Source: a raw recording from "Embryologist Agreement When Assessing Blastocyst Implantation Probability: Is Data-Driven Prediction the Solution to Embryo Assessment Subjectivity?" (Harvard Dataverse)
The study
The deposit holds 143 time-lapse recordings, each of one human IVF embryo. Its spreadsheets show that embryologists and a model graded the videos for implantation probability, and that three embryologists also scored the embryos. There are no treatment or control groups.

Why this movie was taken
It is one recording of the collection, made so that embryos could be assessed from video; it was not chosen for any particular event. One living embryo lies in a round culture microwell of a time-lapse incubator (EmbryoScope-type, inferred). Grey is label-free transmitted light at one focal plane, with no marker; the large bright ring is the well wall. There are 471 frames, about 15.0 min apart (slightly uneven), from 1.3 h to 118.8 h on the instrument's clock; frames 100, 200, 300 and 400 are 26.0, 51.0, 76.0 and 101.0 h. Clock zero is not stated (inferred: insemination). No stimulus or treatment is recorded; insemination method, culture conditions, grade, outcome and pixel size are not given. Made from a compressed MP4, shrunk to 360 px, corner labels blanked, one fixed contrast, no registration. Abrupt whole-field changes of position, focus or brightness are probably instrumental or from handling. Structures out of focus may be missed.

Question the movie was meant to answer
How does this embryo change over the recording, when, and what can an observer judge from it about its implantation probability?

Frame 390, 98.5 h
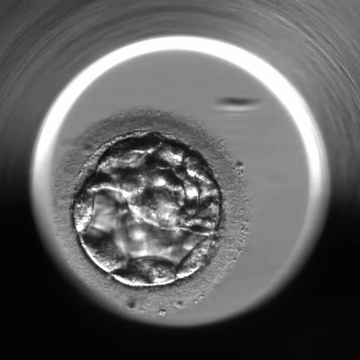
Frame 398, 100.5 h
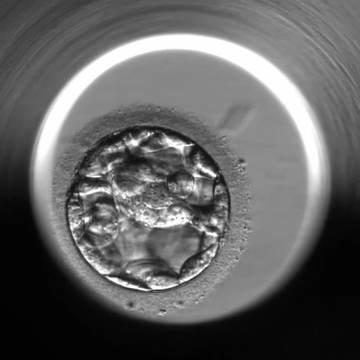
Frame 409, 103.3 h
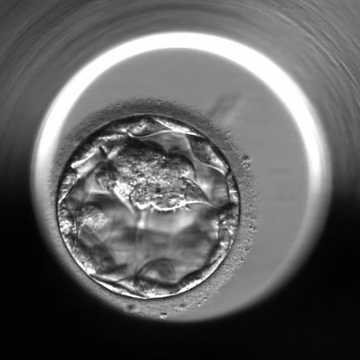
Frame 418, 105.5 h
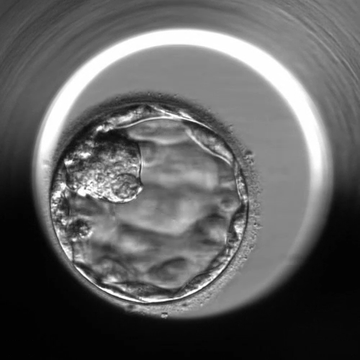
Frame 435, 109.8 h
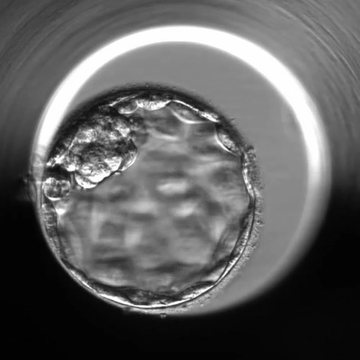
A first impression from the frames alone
Inner cell mass starts slung across the cavity and moves to one pole when its tethers release. Seen: at 101.8-103.3 h the clump lies near the middle of the blastocyst with pointed processes running toward the wall. One 15-minute step later (103.5 h) the right process is gone and the clump has recoiled. It then rounds up against the upper-left wall by 105.5 h while trophectoderm cells at the upper right keep their places. Inference: the processes carried tension, and the embryonic pole was set late by loss of contacts rather than by where the cavity first opened. At 101.8 h the process leaves a smooth, cap-like lobe of the clump where a rounded body stood at 100.5 h, so one cell may have been the anchor. Known: cytoplasmic strings occur in human blastocysts, but their mechanical role is unsettled.

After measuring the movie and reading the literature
Inner cell mass releases one wall, keeps another
In one of four human IVF embryos examined, the clump of future-embryo cells lay between two walls of the blastocyst, lost its link to the right wall, and over about two hours gathered against the upper-left wall, to which it was already joined; whether the lost link was pulling on it was not tested.

The tests that would prove a pulling tether could not be run: there is one focal plane, no marker, no cutting experiment and one image per 15 minutes. The claim is therefore limited to an order of events in one embryo of four viewed.

After about 92 h several cavities opened in this embryo and left the inner mass as a band between them. It collapsed near 96.5 h and re-expanded. By 101-102 h the clump lay between two walls: its upper-left corner joined the upper-left trophectoderm, and a broad, cellular-looking pillar joined it to the right wall. At 408 the clump appeared to span to that wall, at 409 only a fine taper remained, and at 410 it was gone. By 418 the clump lay against the upper-left wall.

Hand tracing puts the centroid 17 px farther right from 405 to 408, 24 px back by 410, and 42 px left of centre by 418. Automatic segmentation agrees on a rightward shift and a 20 px withdrawal, but places the withdrawal wholly at 409-410. The two disagree on shape: hand-traced aspect ratio rises from 1.36 to 2.18, automatic only from about 2.1 to 2.3. My 408 outline reaches the wall while earlier outlines omit the pillar, so strong stretching is not established. The later retreat begins with the largest step, 10 px, but is irregular. The clump was also already moving off centre before release.

Instrumental causes are unlikely. Landmarks moved about 2 px or less per step, and the rim did not rotate around release, while an imposed 10-degree turn was recovered. Radius rose smoothly. Compression, resizing and fixed contrast cannot plausibly create a 20 px move of the clump alone. A single optical plane could hide a contact or movement in depth.

Loss of a loaded contact is my preferred reading, at about 55%; active rounding or migration with passive loss of the pillar is a serious rival. 'Pole set late' is half right: the surviving contact was there beforehand. The single anchor-cell idea is not supported.

Of three other embryos, none showed the exact sequence. CXTQ_1463 lost links and gathered to one side gradually; two showed no discrete release in sampled frames.

The dataset record does not mention this; the paper was not found. The nearest opened work, PMC11532623, already links multi-point cavitation and collapse to forces that may split the inner mass, and strings are common. What is left as new is one visible case of an undivided mass withdrawing from one wall to another it already touched.

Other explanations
1. Active rounding, compaction or migration toward the upper-left wall, with the right pillar passively giving way (about 32%). For: long, irregular movement; offset rising before release. Against: rightward shift just before release and largest measured withdrawal at release.
2. Movement or change of contact in depth, seen through one focal plane (about 10%). Against: trophectoderm, zona and clump remain sharp; not excluded, as no other plane exists.
3. Rotation, drift or handling (about 1%). Against: 0 deg rim rotation with positive control; landmarks still.
4. Blastocyst collapse (about 2%). Against: steady rise of radius.
On the first reader's extra claims: 'pole set late' is only partly right, since the final contact pre-existed; 'one anchor cell' is not supported, because the rounded body is a lobe above a separate pillar.

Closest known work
Nearest: PMC11532623 (opened), review: multi-point cavitation and collapse/re-expansion put forces on a loose inner cell mass and may split it. Same setting; here one mass stays whole and withdraws from one wall. 
PMC10366360 (opened): strings in 81% of 208 human blastocysts, thick in 24% of those; transport discussed; no release or displacement of the mass in the passages read.
PMC9366165 (opened): strings in 79% of 1,267; may arise from trophectoderm migration; no mass displacement in the passages read.
PMC6912163 (opened): mouse; several fluid pockets coalesce to form the abembryonic pole; no contact release in the passages read.
Ebner 2020 and Salas-Vidal 2004 seen only as citations, not opened.
Left as new: one recorded loss of a broad second wall contact followed by withdrawal to a contact already present.

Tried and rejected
Texture segmentation before 405 merged or missed cells. First circle fit underestimated radius, replaced in a check. Edge finder gave false or no values before 410. Ring-patch landmark saturated. Rim correlation over 403-418 too weak. Not run, for want of calls: blind re-tracing or patch tracking inside the clump across 405-410, rotation in CXTQ_1463, frame-by-frame review of RLOF_915 and SRYH_827. Not possible: other focal planes, tension, cell identity, implantation relevance (no grade or outcome given). Ten literature searches found no such sequence, many hits off-topic: weak evidence of absence.

